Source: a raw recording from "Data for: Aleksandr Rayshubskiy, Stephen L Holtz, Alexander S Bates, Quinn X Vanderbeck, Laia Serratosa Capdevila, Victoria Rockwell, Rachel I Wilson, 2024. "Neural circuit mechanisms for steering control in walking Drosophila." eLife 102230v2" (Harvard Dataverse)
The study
The paper concerns neural circuits for steering in walking Drosophila. This part of the deposit holds 177 two-photon trials of the central complex, from four experimental and four control flies. Puffs, presumably of ATP, seem meant to activate P-EN1 neurons through the ATP-gated channel P2X2; controls appear to lack the P-EN1 driver.

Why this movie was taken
It is one trial of that collection, from experimental fly 19, not chosen for what it shows. Folder and file names suggest GCaMP6f in E-PG compass neurons and P2X2 in P-EN1. The fly is alive, inferred to be tethered on a ball; walking is not shown. Top: green is channel 1 (inferred GCaMP6f), magenta the red detector (source unknown). Bottom: green dF/F of the same field, black-red-yellow-white for 0 to 2.5, with each pixel's 20th percentile as F. 250 frames, 0.242 s each, cover 60.5 s. Inferred puffs: 6.0, 13.1, 22.7, 30.0, 42.0, 49.9 and 59.6 s; substance, dose and site are unrecorded. Each frame averages 3 volumes of 16 planes, so depths overlap; smoothed, without motion correction, so brain movement can change dF/F. Neuropil (possibly the ellipsoid body), orientation and scale are not stated.

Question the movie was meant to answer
Does the calcium signal in the inferred E-PG neurons change over the trial, where, and does any change relate to the puffs?

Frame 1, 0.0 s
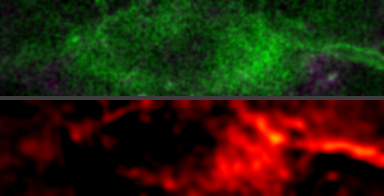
The E-PG compass neurons already hold a localized sector of raised calcium before any inferred puff. GCaMP6f fluorescence is strongest in one flank of what looks like a ring with a dim centre, probably the ellipsoid body. dF/F is high in the same flank, reaching roughly half the scale or more at one spot, while the opposite flank sits near baseline, so the asymmetry is not just denser labelling. A neurite bundle leaving on the active side is also elevated, perhaps E-PG axons bound for the gall or protocerebral bridge, although brain movement could inflate dF/F in so thin a structure.

In other work, each E-PG neuron samples a wedge of the ellipsoid body and sends its axon to the bridge and gall. Recurrent excitation and broad inhibition confine activity to one bump that encodes heading. P-EN1 neurons carry turning signals from the bridge back to the ellipsoid body with an angular offset, pushing the bump around as the fly turns.

The experiment probes that link: ATP should open P2X2 in P-EN1 cells, depolarize them and so shift the E-PG bump. The first inferred puff comes at 6.0 s, so this sector is the starting position, consistent with a bump, though one frame cannot show that it moves.

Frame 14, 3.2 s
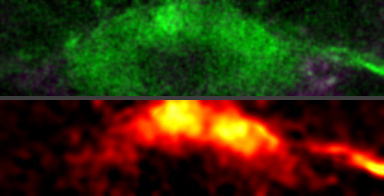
The E-PG population relocates its activity around the ring before any inferred puff, so this shift is spontaneous and supports reading the first sector as a moving bump. Calcium first strengthens toward the upper part of the starting flank, then collapses by about 1 s. A weak patch appears low on the opposite flank at 1.5 s, and the starting flank is active again by 2.2 s. Between 2.7 and 3.2 s the activity climbs through neighbouring wedges, from the lower part of that flank to its shoulder and on to the upper arc, where dF/F is now far higher than at the start, while the lower flank falls back.

This ordered climb is what a rotating bump should look like. Probably turning signals from P-EN neurons, or visual input, are driving it as the fly turns, but walking is not shown. The two peaks on the arc could be neighbouring wedges, or a bump moving during the averaged volumes. The neurite bundle stays elevated even while the ring is dim, partly because the brain shifts, but its main strand brightens as the arc lights up, so it may carry axons from those wedges.

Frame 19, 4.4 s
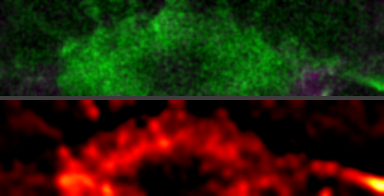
The E-PG population lets its upper-arc bump fade and becomes active more weakly and broadly around the ring, still about 1.6 s before the first inferred puff. Calcium near the top of the arc peaks at 3.4 s, reaching the end of the dF/F scale, then falls. By 3.9 s the strongest wedge lies nearer the starting flank, a small shift along the arc. At 4.1 s a faint patch appears on the opposite flank, and by 4.4 s that is the most active part of the ring.

The fall over several frames fits spiking moving elsewhere while GCaMP6f calcium clears. The lower ring stays near baseline throughout, so the bump probably either jumped or passed quickly over the opposite shoulder, where weak calcium links the arc to the new patch. The brain shifts strongly at 4.4 s, which makes the new patch look lower than it is and probably exaggerates the diffuse ring outline. The opposite flank does brighten in raw fluorescence, favouring real activity there.

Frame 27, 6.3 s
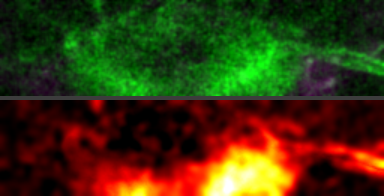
The E-PG population gathers its diffuse activity into one strong bump, which then crosses the lower ring around the first inferred puff. From 4.6 to 5.3 s, calcium builds in the flank opposite the neurite bundle while the rest of the ring quiets, as expected if recurrent excitation and broad inhibition restore a single winner. By 5.6 s this bump is stronger and already lower, before the puff at 6.0 s. At 6.1 s it extends into the lower ring, and by 6.3 s the bundle-side flank dominates, near the top of the dF/F scale, with a weaker patch left behind, probably calcium still clearing.

The fast crossing fits P-EN1 cells being depolarized through P2X2 and pushing the bump, but a spontaneous turn could explain it, since the bump moved as abruptly before any puff. The dim centre and bundle also shift, bringing more lower ring into view and perhaps inflating dF/F there, but brain motion alone would not readily swap the brighter flank.

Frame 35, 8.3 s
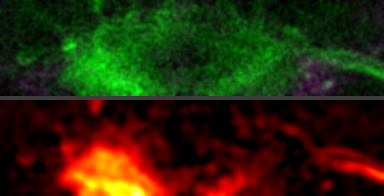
The E-PG population pushes its bump to a peak on the bundle-side flank, then returns it within about 1.5 s to the opposite flank, roughly where it sat before the puff. Calcium saturates the dF/F scale at 6.6 s, about 0.6 s after the inferred puff, and by 7.0 s it is retreating toward the lower ring. At 7.3 to 7.5 s both lower flanks are active; the bundle side then fades to near baseline by 8.0 s while the opposite flank strengthens and spreads upward. Raw fluorescence swaps sides too, so motion alone is unlikely.

The double patch probably combines new activity with GCaMP6f calcium still clearing, although two wedges could briefly compete. This out-and-back course would suit a short P-EN1 push followed by heading inputs restoring the bump, but two spontaneous turns remain possible. The neurite bundle also dims as its flank quiets, hinting that it carries some real activity from those E-PG cells.

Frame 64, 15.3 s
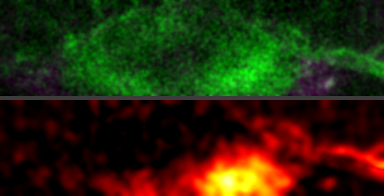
The E-PG population first carries its bump up the arc and back with no puff, then moves it to the bundle-side flank around the second inferred puff at 13.1 s. At 9.5 s the bump spans the opposite flank and upper arc; it sits on the arc at 10.7 s and is back low on the flank by 11.7 to 12.9 s. The fading trail at 11.7 s suggests activity passing through neighbouring wedges. The bump still holds the opposite flank at 13.1 s; by 13.6 s both sides of the lower ring are active with the peak already on the bundle side, and by 14.1 s that flank saturates in dF/F while the upper arc stays quiet. The route was therefore probably again through the lower ring.

The matching start, direction and endpoint after both puffs strengthen the case for a P-EN1 push, though two events cannot exclude turns. A patch reappears low on the opposite side at 14.6 to 14.8 s, but the bundle-side bump recovers and still leads at 15.3 s, later than after the first puff, so return is not stereotyped.

The neurite bundle stays bright while its flank is dark, so it probably carries axons from several wedges and cannot be read as that flank alone.

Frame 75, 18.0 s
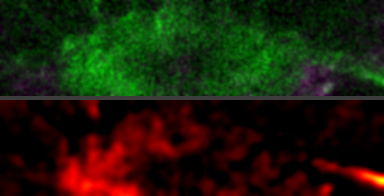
The E-PG population moves its bump off the bundle-side flank and back to the opposite flank, about 3 to 5 s after the second inferred puff and with no new one. Calcium stays strong in the lower part of the bundle-side flank until 15.8 s, drops by 16.3 s, then recovers higher on the same flank at 16.5 s. By 17.0 s it is fading; from 17.3 to 17.7 s weak activity is spread over the arc and the lower parts of both flanks, and by 18.0 s the opposite flank leads while the bundle side is near baseline.

The climb at 16.5 s starts as if the bump were continuing over the arc rather than reversing, but the crossing itself is not seen: the arc stays weak, and the opposite flank appears in its lower part before its shoulder. A handover between flanks fits at least as well as rotation. A spontaneous turn is the likelier driver this late. The brain shifts strongly from 17.0 to 17.7 s, which probably inflates dF/F at the opposite lower edge, but raw fluorescence also switches sides.

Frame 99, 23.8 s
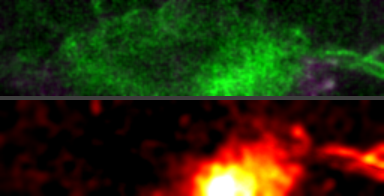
The E-PG population holds its bump on the flank opposite the neurite bundle for about 4 s, then relocates it to the bundle-side flank just after the third inferred puff at 22.7 s. The bump strengthens at 19.0 s, stretches up the arc at 19.9 s, and is low on the flank again by 20.9 to 21.9 s. It is modest but steady through 22.6 s. It weakens at 22.8 s, in the first frame after the puff, and by 23.1 s the bundle-side lower ring leads, with a weak trail toward the old flank. By 23.3 to 23.8 s the lower bundle-side flank saturates in dF/F while the old flank is near baseline, and raw fluorescence agrees.

A third arrival at the same place, with the whole transfer within about half a second of the puff, makes chance turns less likely. In other work, activating P-EN neurons raises E-PG calcium [PMC5440168], so P2X2 drive reaching one part of the P-EN1 array may be imposing a location here rather than a fixed push. Low start and end positions and the trail favour the lower-ring route, but a jump is possible.

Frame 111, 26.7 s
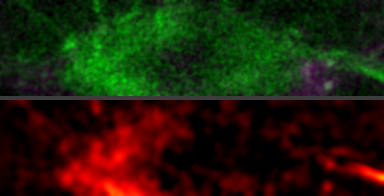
The E-PG population gives up its puff-associated position and rebuilds a weaker bump on the opposite flank, about 2 to 4 s after the third inferred puff and before the next. Calcium on the bundle-side flank first spreads upward at 24.3 s, falls steeply by 24.8 s, then holds higher on the same flank at 25.0 s. At 25.3 s both sides are weak, and by 25.5 s the opposite flank leads in its lower part. The bump then extends up toward the arc by 26.7 s.

The bump was climbing its flank, away from the lower ring, just before it vanished, and the arc stays quiet, so this return looks more like a handover between flanks than travel along either route. A faint lower opposite patch at 24.8 s shows that side already competing. Probably the P-EN1 drive wanes and heading inputs, or a turn, restore the old position. The post-puff bump was brighter in raw fluorescence as well as dF/F, consistent with P-EN1 cells adding excitation to E-PG neurons. The neurite bundle remains elevated after its flank darkens.

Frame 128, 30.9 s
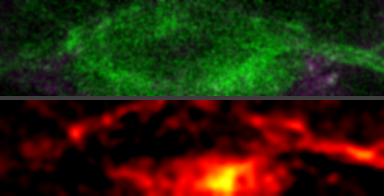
The E-PG population makes a spontaneous excursion through the lower ring and back, and then moves its bump into the lower bundle-side ring within about 0.9 s of the fourth inferred puff at 30.0 s. The bump strengthens on the opposite flank at 27.5 s, drops into the lower ring by 28.7 s, is weak on both lower sides at 29.4 s, and weakly leads on the lower bundle side at 29.6 to 29.9 s. By 30.1 to 30.4 s it again occupies the opposite flank, so this crossing starts where earlier ones did.

At 30.6 s the lower ring is active on both sides, and at 30.9 s peak calcium lies on the bundle side with a weaker trail back to the old flank, a clear case for the lower-ring route. Repeated timing favours P-EN1 drive, but the excursion just before the puff reached the same side unaided, though much more weakly, so turns can push the same way. Thin elevated ring edges indicate that the brain shifted at 28.7 to 29.4 s and again from 30.4 s, probably exaggerating lower-ring dF/F; at 30.9 s raw fluorescence also favours the bundle side.

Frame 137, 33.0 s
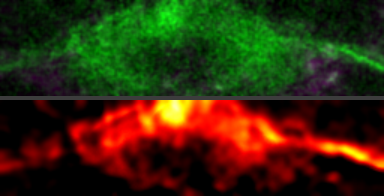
The E-PG population holds its puff-associated bump only briefly, then re-forms it higher on the bundle-side flank and next on the upper arc, with no new puff. Calcium in the lower bundle-side ring peaks at 31.1 s, about 1.1 s after the fourth inferred puff, and collapses by 31.6 s to a weak ring in which the opposite lower side slightly leads. The bundle-side flank lights up at 31.8 to 32.1 s, fades by 32.6 s, and by 33.0 s the arc nears the top of the dF/F scale, with weaker activity down to that flank.

The sequence suggests rotation continuing up over the arc, a fuller version of the climb seen after the second puff, but the weak intervals also allow jumps. Return to the opposite flank is therefore not automatic; heading inputs or a turn probably take over as P-EN1 drive wanes. Brain movement may exaggerate the abrupt dimming at 32.6 s. The main strand of the neurite bundle brightens with the arc at 33.0 s, as it did at 3.2 s, and raw fluorescence also brightens locally on the arc.

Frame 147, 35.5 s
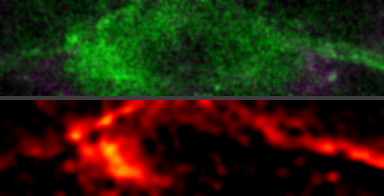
The E-PG population carries its bump from the upper arc down onto the flank opposite the neurite bundle, 3.5 to 5.5 s after the fourth inferred puff and with no new one. Calcium on the arc fades from near the top of the dF/F scale at 33.0 s, and the bundle-side flank is quiet by 33.8 s. The opposite flank joins in at 34.3 s. Arc and flank are then active together through 35.0 s, the arc's peak lying nearer that flank at 34.7 s, before the low flank alone dominates at 35.5 s, in raw fluorescence too.

This overlap through adjoining wedges looks more like gradual rotation than a jump, although slow GCaMP6f clearance blurs the handover. It supports the earlier reading of continued rotation over the arc, apparently completing a loop back to the pre-puff position. A turn or heading inputs probably drive this late leg, since the P-EN1 effect should have waned. The thin outer rim and bundle remain elevated separately, so they do not mark the bump.

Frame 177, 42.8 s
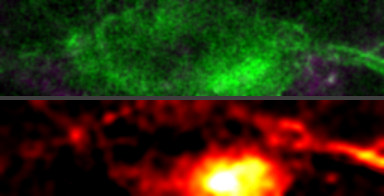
The E-PG population wanders spontaneously through the upper arc, the flank opposite the neurite bundle and the lower ring, then concentrates strong activity in the lower bundle-side ring within about 0.6 s of the fifth inferred puff at 42.0 s. Calcium is high on the arc at 36.7 s, weak over arc and flank at 37.9 s, and on the opposite flank at 38.6 s. It then spreads weakly along both sides of the lower ring at 39.1 to 39.6 s, returns low on the opposite flank by 40.3 s, and climbs to its shoulder and the arc by 41.3 s. The bump still spans upper flank and arc at 42.0 to 42.3 s; by 42.5 s the lower bundle side leads with only a remnant on the arc, and by 42.8 s it saturates dF/F and clearly leads in raw fluorescence.

This endpoint matches those after earlier puffs, although the bump began nearly across the ring. That favours P2X2-driven P-EN1 cells imposing a location over a fixed rotation. The low opposite flank never lights up during the transfer, so a jump is likelier than travel through the lower ring. A branch of the neurite bundle brightens with the new bump, suggesting that it carries axons from those wedges. Brain position changes too little here to explain so large a transfer.

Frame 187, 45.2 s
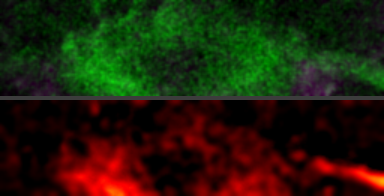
The E-PG population sustains its puff-associated bump for about a second, then abandons it for a weaker one low on the opposite flank, with no new puff. Calcium in the lower bundle-side ring is strongest at 43.2 to 43.5 s, up to 1.5 s after the fifth inferred puff, while the rest of the ring stays near baseline, as expected if broad inhibition silences competing wedges. At 44.0 s the bump weakens and extends higher on its flank, then collapses by 44.5 s as the opposite flank lights up; that flank leads weakly at 45.2 s, in raw fluorescence too.

The upper arc never brightens strongly, and the last shift is away from the lower ring, so this return looks more like a handover between flanks than a traceable rotation. Probably P-EN1 drive wanes and heading inputs re-form a bump, though a spontaneous turn would also fit. Brain movement, seen in the sharpened ring rim at 44.5 s, may steepen the collapse.

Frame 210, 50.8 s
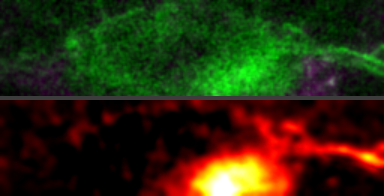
The E-PG population re-forms its bump on the opposite flank, loses it, rebuilds it there, then concentrates intense activity in the lower bundle-side ring within 0.9 s of the sixth inferred puff at 49.9 s. Calcium on the opposite flank is strongest at 45.7 to 45.9 s, then gives way to weak activity on both lower sides at 47.1 to 48.1 s, slightly favouring the bundle side. The opposite flank recovers by 48.8 s and still leads at 49.8 s, so the large transfer had not begun just before the puff. At about the puff both lower sides are faint; by 50.3 s the bundle side leads, and by 50.8 s the new bump saturates dF/F, leads clearly in raw fluorescence, and the old flank is near baseline, as expected if broad inhibition suppresses it.

A sixth similar endpoint strengthens the case for P2X2-driven P-EN1 cells imposing a location, though a turn startled by the puff itself would need control flies to exclude. The route is unresolved. Sharpened rim and bundle at 46.2 and 50.8 s indicate brain shifts that may exaggerate dF/F.

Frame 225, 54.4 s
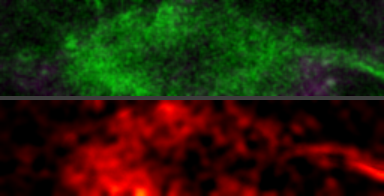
The E-PG population rotates its puff-associated bump up the bundle-side flank, then lets it collapse and begins to re-form it weakly on the opposite flank, with no new puff. Calcium in the lower bundle-side ring eases by 51.5 s, spreads up the flank at 52.0 s and brightens again near the arc at 52.5 s, about 2.6 s after the sixth inferred puff. The lower wedges fade as the upper ones rise, in raw fluorescence too, so this is new activity in neighbouring E-PG cells rather than lingering calcium.

The climb resembles those after the second and fourth puffs and probably reflects turning or heading inputs as P-EN1 drive wanes. The bump does not then clearly cross the arc: at 53.2 s weak activity again favours the lower bundle side, and at 53.9 s the ring is dim and patchy. By 54.4 s the low opposite flank leads, with a weaker patch on the arc. The return route is therefore unresolved, and a brain shift at 53.9 s may deepen the dimming.

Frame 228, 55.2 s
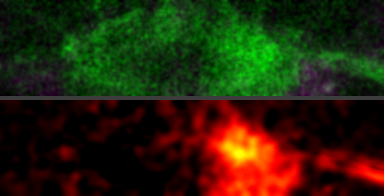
The E-PG population drops the weak bump it had begun to re-form on the opposite flank and builds a strong one on the bundle-side flank, about 5 s after the sixth inferred puff and 4.4 s before the next. At 54.7 s calcium is weak and nearly even around the ring; by 54.9 s the bundle-side flank is broadly active, and by 55.2 s it peaks at mid-flank, well up the dF/F scale, while the opposite flank falls to near baseline. Raw fluorescence also switches sides.

No peak passes along the arc or lower ring, so this looks more like a jump between competing wedges, with the winner suppressing the loser, though a rotation faster than GCaMP6f can follow is possible. A turn or heading input probably drives it. Strong bundle-side activity is therefore not unique to puffs, although this bump peaks higher on the flank, in wedges other than those that saturate after puffs. The neurite bundle does not brighten with this flank, as expected if its main strand serves the arc instead.

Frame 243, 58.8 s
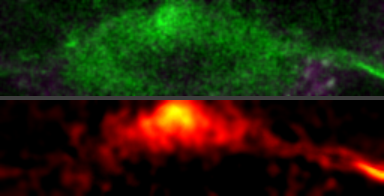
The E-PG population holds its bump on the bundle-side flank for about 2 s, then rotates it up onto the upper arc, still without a puff. From 55.2 to 56.9 s the bump weakens and wavers, sagging toward the lower ring at 56.4 s and recovering higher by 56.9 s. At 57.6 s only faint calcium remains along the arc. From 57.8 to 58.3 s strong activity spans the arc and its bundle-side shoulder, and by 58.8 s the peak is at the top, in raw fluorescence too, while both lower flanks are near baseline.

The peak's passage through adjoining wedges favours rotation over a jump for this last step, probably driven by a turn. The dip at 57.6 s comes with little brain displacement, so it may be a genuine lapse. The main strand of the neurite bundle brightens as the bump reaches the arc, as it did at 3.2 and 33.0 s, so it probably carries axons from those wedges. The seventh inferred puff, 0.8 s away, could therefore find the bump high on the arc, a useful test of whether P-EN1 drive imposes a location or a fixed rotation.

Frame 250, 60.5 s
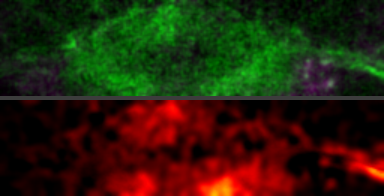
The E-PG population strengthens its bump on the upper arc around the seventh inferred puff at 59.6 s, then abruptly loses it as activity appears in the lower ring. Calcium reaches the end of the dF/F scale at 59.8 to 60.0 s without leaving the arc, and weakens slightly at 60.3 s. By 60.5 s only a faint patch remains there, while the lower bundle-side ring leads, with a weaker patch low on the opposite side.

This time the bump started high on the arc yet again ends near the usual place about 0.9 s after the puff, favouring P-EN1 drive imposing a location over a fixed rotation. No peak crosses either flank, so a jump is likelier than a traceable rotation. Raw fluorescence also rises in both lower sides, but the ring and bundle shift, so brain movement probably exaggerates the swap. The recording stops before a single winner forms, and spontaneous moves in this trial mean control flies must settle causation.

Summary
E-PG neurons normally hold one local calcium bump in the ellipsoid body, which in other work encodes heading: recurrent excitation sustains it, broad inhibition silences competing wedges, and P-EN1 cells push it during turns. Here a ring-like neuropil, probably the ellipsoid body, usually carried one active sector. It moved before any puff, climbing one flank to the upper arc by 3.2 s. After each of the first six inferred puffs, calcium became concentrated low on the bundle-side flank within the first second, usually within 0.2 to 0.7 s (6.3, 13.6, 23.1, 30.9, 42.5 and 50.3 s). It stayed on that flank for about one to four seconds, often climbing it, before leaving. Afterwards the bump usually re-formed on the opposite flank, mostly by weak handovers whose route is unclear, once clearly over the arc (33.0 to 35.5 s). It also moved without puffs, including onto the bundle-side flank at 55.2 s. After the seventh puff, activity left the arc and weakly led in the lower bundle-side ring at 60.5 s, when recording stopped.

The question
Yes, E-PG calcium changes strongly and locally, with the bump relocating among both flanks, the upper arc and the lower ring; raw and shift-corrected fluorescence agree, so brain movement alone is unlikely. Six inferred puffs were each followed by a new bundle-side bump, usually saturating dF/F, and the seventh by a weaker version in the last frame. Outside these responses the same lower wedges were comparably active only briefly at 2.2 s, and puff times shifted along the trial rarely match as well (about 1% of shifts). That favours a puff effect. In another experimental fly all three puffs of one trial ended on a low flank, whereas two trials of one control fly showed spontaneous moves but no consistent post-puff position. Weaker moves to the bundle side also occurred without puffs (29.6, 55.2 s), the bump was already extending downward before the first puff, and puff times are inferred. Walking records and more controls are needed to separate P-EN1 drive from turning.

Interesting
The bump reached nearly the same wedges from different starts: low on the opposite flank before most puffs, but on its upper shoulder and the arc before the fifth and high on the arc before the seventh. P-EN1 drive may impose a location, perhaps set by which bridge glomeruli are reached, rather than a fixed rotation. Moderately sure, since one of three puffs in another trial of this fly lit the lower ring toward the other side first; moving the pipette should move the endpoint.

Strands of the neurite bundle tracked different wedges: the main strand brightened with the upper arc (3.2, 33.0, 58.8 s) and an upper branch with the lower bundle-side flank after puffs. The bundle may hold E-PG axons sorted by wedge. Moderate confidence, because brain shifts also change its brightness; tracing single strands would test it.

E-PG activity often became weak and diffuse between strong bumps (25.3, 44.5, 54.7 s). The network may briefly lose its single winner, letting a new bump form elsewhere instead of rotating there. Low confidence, because GCaMP6f decay, averaged volumes and brain shifts could mimic this; faster imaging with walking records would test it.

After puffs the bump repeatedly returned to the opposite flank after different delays. A remembered or visually anchored heading could restore it. Low to moderate confidence, since returns were not automatic and the fly may have turned; test in darkness, with a rotated visual cue, and while tracking the ball.

